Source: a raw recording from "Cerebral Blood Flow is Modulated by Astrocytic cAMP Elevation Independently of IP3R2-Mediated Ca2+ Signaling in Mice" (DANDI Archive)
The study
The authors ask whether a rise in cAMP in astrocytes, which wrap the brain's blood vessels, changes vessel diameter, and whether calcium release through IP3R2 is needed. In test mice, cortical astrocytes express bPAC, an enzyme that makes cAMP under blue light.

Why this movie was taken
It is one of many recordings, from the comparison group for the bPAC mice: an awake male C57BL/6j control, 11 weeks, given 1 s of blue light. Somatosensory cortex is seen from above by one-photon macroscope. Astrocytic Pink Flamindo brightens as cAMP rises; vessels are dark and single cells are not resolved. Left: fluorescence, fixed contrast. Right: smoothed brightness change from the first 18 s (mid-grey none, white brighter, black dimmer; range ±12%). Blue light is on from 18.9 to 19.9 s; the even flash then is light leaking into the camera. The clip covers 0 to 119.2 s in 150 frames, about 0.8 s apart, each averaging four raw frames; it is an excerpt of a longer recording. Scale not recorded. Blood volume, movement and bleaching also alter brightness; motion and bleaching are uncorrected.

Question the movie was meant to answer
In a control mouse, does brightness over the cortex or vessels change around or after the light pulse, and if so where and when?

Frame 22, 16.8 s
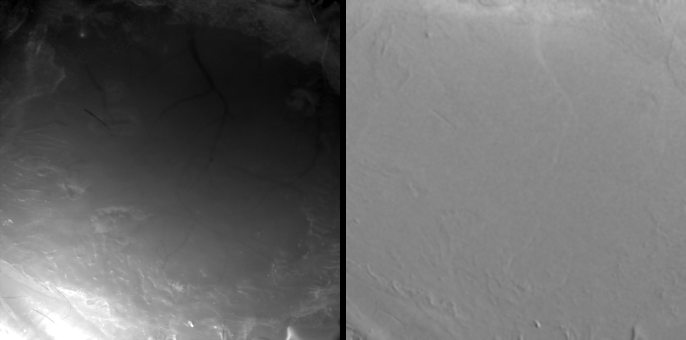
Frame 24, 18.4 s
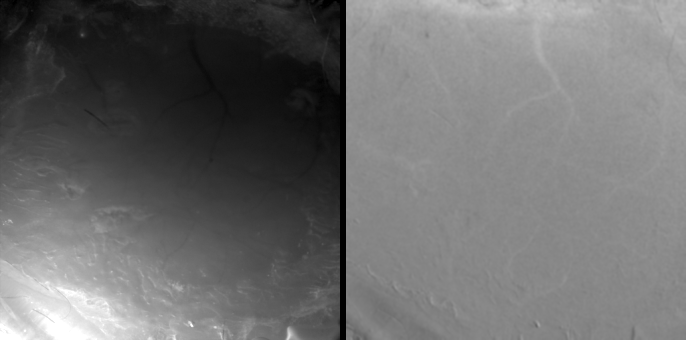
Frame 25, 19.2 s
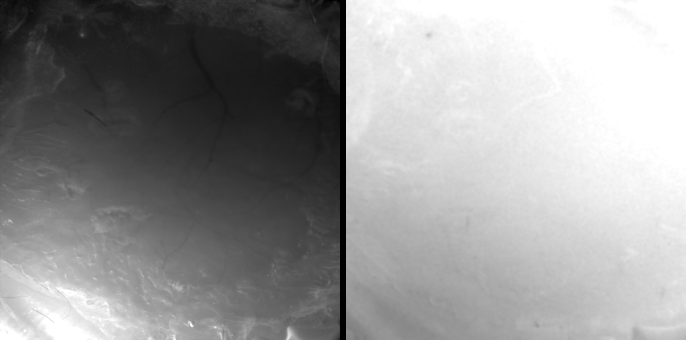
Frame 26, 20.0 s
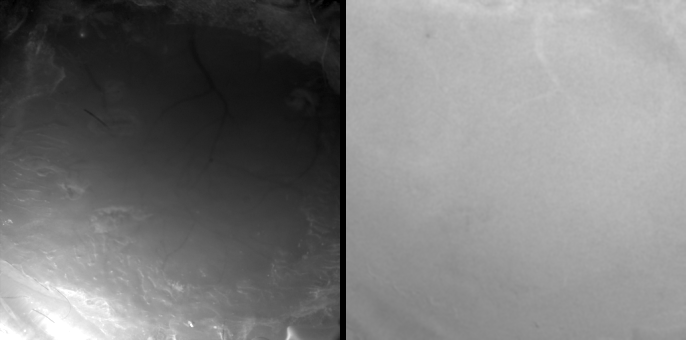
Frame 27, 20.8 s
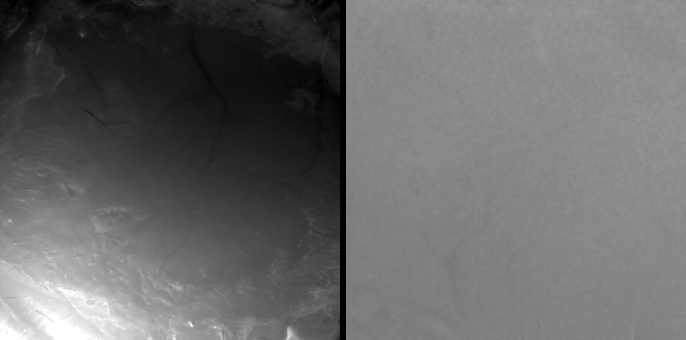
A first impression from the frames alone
Vessel filling after the light resembles the filling after a movement with no light. Seen: after the shift at 16.8 s the vessels empty, then fill clearly from 25.6 to 28.0 s, first in the opposite vessel and the trunk near its fork, later in the upper trunk. After the shift at 75.2 s, with no pulse, they empty again, the trunk near its fork is clearly dark by 83.2 s and all fill by 88.8 s, in a similar order. The delay to clear filling is about 8 to 9 s both times. Inference: a movement or arousal sequence (emptying, then overshoot) could produce the apparent post-light dilation, because the first movement came only about 2 s before the pulse. The 75 s event is a natural no-light comparison inside the recording. There are only two events, and ongoing vasomotion could align by chance. Reported arterial peaks about 3 s after running begins do not explain an 8 s delay, so the delay itself is unexplained.

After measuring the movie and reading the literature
Vessel refilling after movement shows no consistent overshoot
In awake control mice, brain-surface vessels paled briefly during all 11 small brain movements tested away from a light pulse, but afterwards they returned on average to where they had been, so movement alone does not explain the extra darkening seen after the pulse in this recording.

Tests that came out against the proposal, or could not be run, come first. Against its own pre-event level the vessel tree ends 0.40% darker after the pulse, but 0.01-0.03% lighter after the 75.2 s movement without a pulse. Behaviour, vessel type and diameter are not available, and the source paper could not be found.

The first reader saw vessels empty and fill after two brain movements, only one of them near the pulse, with the same 8-9 s delay, and inferred that movement could imitate dilation after light. The movements and the paling are real. Both displacements are under 0.2 pixel, and simulating such a shift gives at most 0.14% against 0.5-0.8% measured. Frame noise is about 0.08%.

The refilling looked like overshoot for two reasons. The vessels were already dark before the second movement, and the grey reference, the first 18 s, contains three pale episodes. The common delay comes from a fixed threshold: both events half-recover in 4.0 s and regain their own levels in 5.6 and 8.8 s.

The refutation test was run on movement alone. In four awake control recordings from three mice, vessels paled in 11 of 11 movements with no pulse nearby, and the late change averaged -0.02%. Five of 11 ended below their starting level, but only one by 0.2% or more. A selection by paling gave +0.03% over 30 overlapping episodes, 12 below zero. In a second recording of this mouse, paling preceded the pulse by 2 s and no extra filling followed; none of the three other awake controls filled as much. Under anaesthesia vessels stayed flat. The bPAC mouse gave -1.63%, so the measurement detects filling.

Some measurements favour the reader. In the darkest stretch after 75.2 s the lower trunk is 0.28% and the pool 0.12% darker than before, within what 21% of random times give. A small local overshoot is not excluded. Seven of the 11 movements come from one recording.

Four-frame averaging blurs onsets by up to 0.8 s, so it limits the filling order but cannot create a level lasting several seconds. The choice of excerpt and baseline can make recovery look like overshoot, and I think it did (inference, about 75%).

The modest darkening after this one pulse remains open: slow calming is likeliest, while light-evoked dilation in awake opsin-free controls is published (PMC10487464). Early blood decreases in large veins during running are also known (PMC11931294). What might be new is limited to paling with very small movements, whose cause is untested.

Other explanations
1. The reader's idea: movement or arousal gives emptying then an 8-14 s overshoot mimicking photodilation. For: lower trunk -0.28; the first movement did precede the pulse by 2 s; 5 of 11 movements end slightly darker. Against: mean of 11 is -0.02; only 1 of 11 at or below -0.2; the same paling-then-pulse sequence in rec_16130337 gave no filling. About 15%.
2. Light, seen by the mouse or acting on the vessel wall, caused the post-pulse darkening. For: published in awake opsin-free controls (PMC10487464) and as photodilation (PMC5290324); of the two main events only the post-pulse one ends below its pre-level. Against: 0 of 3 other awake controls match, one goes the opposite way; about 6% of random times are as low. About 30% for that part.
3. Slow spontaneous change: the mouse calms after an active first 18 s. For: pale episodes are larger before the pulse; levels wander in awake controls. Against: begins within 8 s of the pulse. About 55% for that part.
4. Displacement, light leak or averaging artefact. Simulated 0.17 px shift gives at most 0.14% against 0.5-0.8%; leak confined to frames 25-26. Below 5% for the paling.

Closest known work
Nearest: PMC10487464 (opened in passages). Awake C57BL/6 controls, thinned skull, macroscope, blue LED for 3 s: arterioles widened by 17.9% at most in the first 10 s without opsin, attributed to seeing the light and startle, direct light action not excluded. Same kind of preparation and control; differs in plasma label, 3 s light, and no movement-triggered analysis in the passages read.
PMC11931294 (opened in passages): running gives an early blood decrease in draining and meningeal veins, then increases peaking at about 3 s. Same sign as the early paling; differs in running, spectroscopy and identified vessels. What is left as new is at most the small-movement, no-overshoot form, with vessel type unknown.
PMC5290324 (opened in passages): blue light dilates arterioles in naive mice, including under ketamine-xylazine. The ketamine-xylazine control here showed no filling.
PMC8802326 (opened in passages): small twitches drive strong blood-volume changes; vasodilation is described, opposite to this paling.
PMC7556878 (opened in passages): running rapidly dilates pial arterioles, also opposite in sign.
PMC6981284 (opened in passages): an air puff gave no detectable astrocyte cAMP change.

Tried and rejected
Cross-movie masks in a check were misaligned for the same mouse (anaesthetised trunk depth +2.2%) and replaced in a check (trunk depth -5.3 to -6.6%); the anaesthetised side-branch mask still missed its vessel (+0.3%) but trunk traces were flat. A check failed on a software argument. A check's autocorrelation (22-74 s) showed no strong rhythm. The first test triggered on paling, which can bias selection; a check repeated it triggered on displacement alone. Not possible: test against recorded behaviour, arteries versus veins, vessel diameter, pulses in all control recordings, or the raw 5 Hz frames (four averaged per frame here).

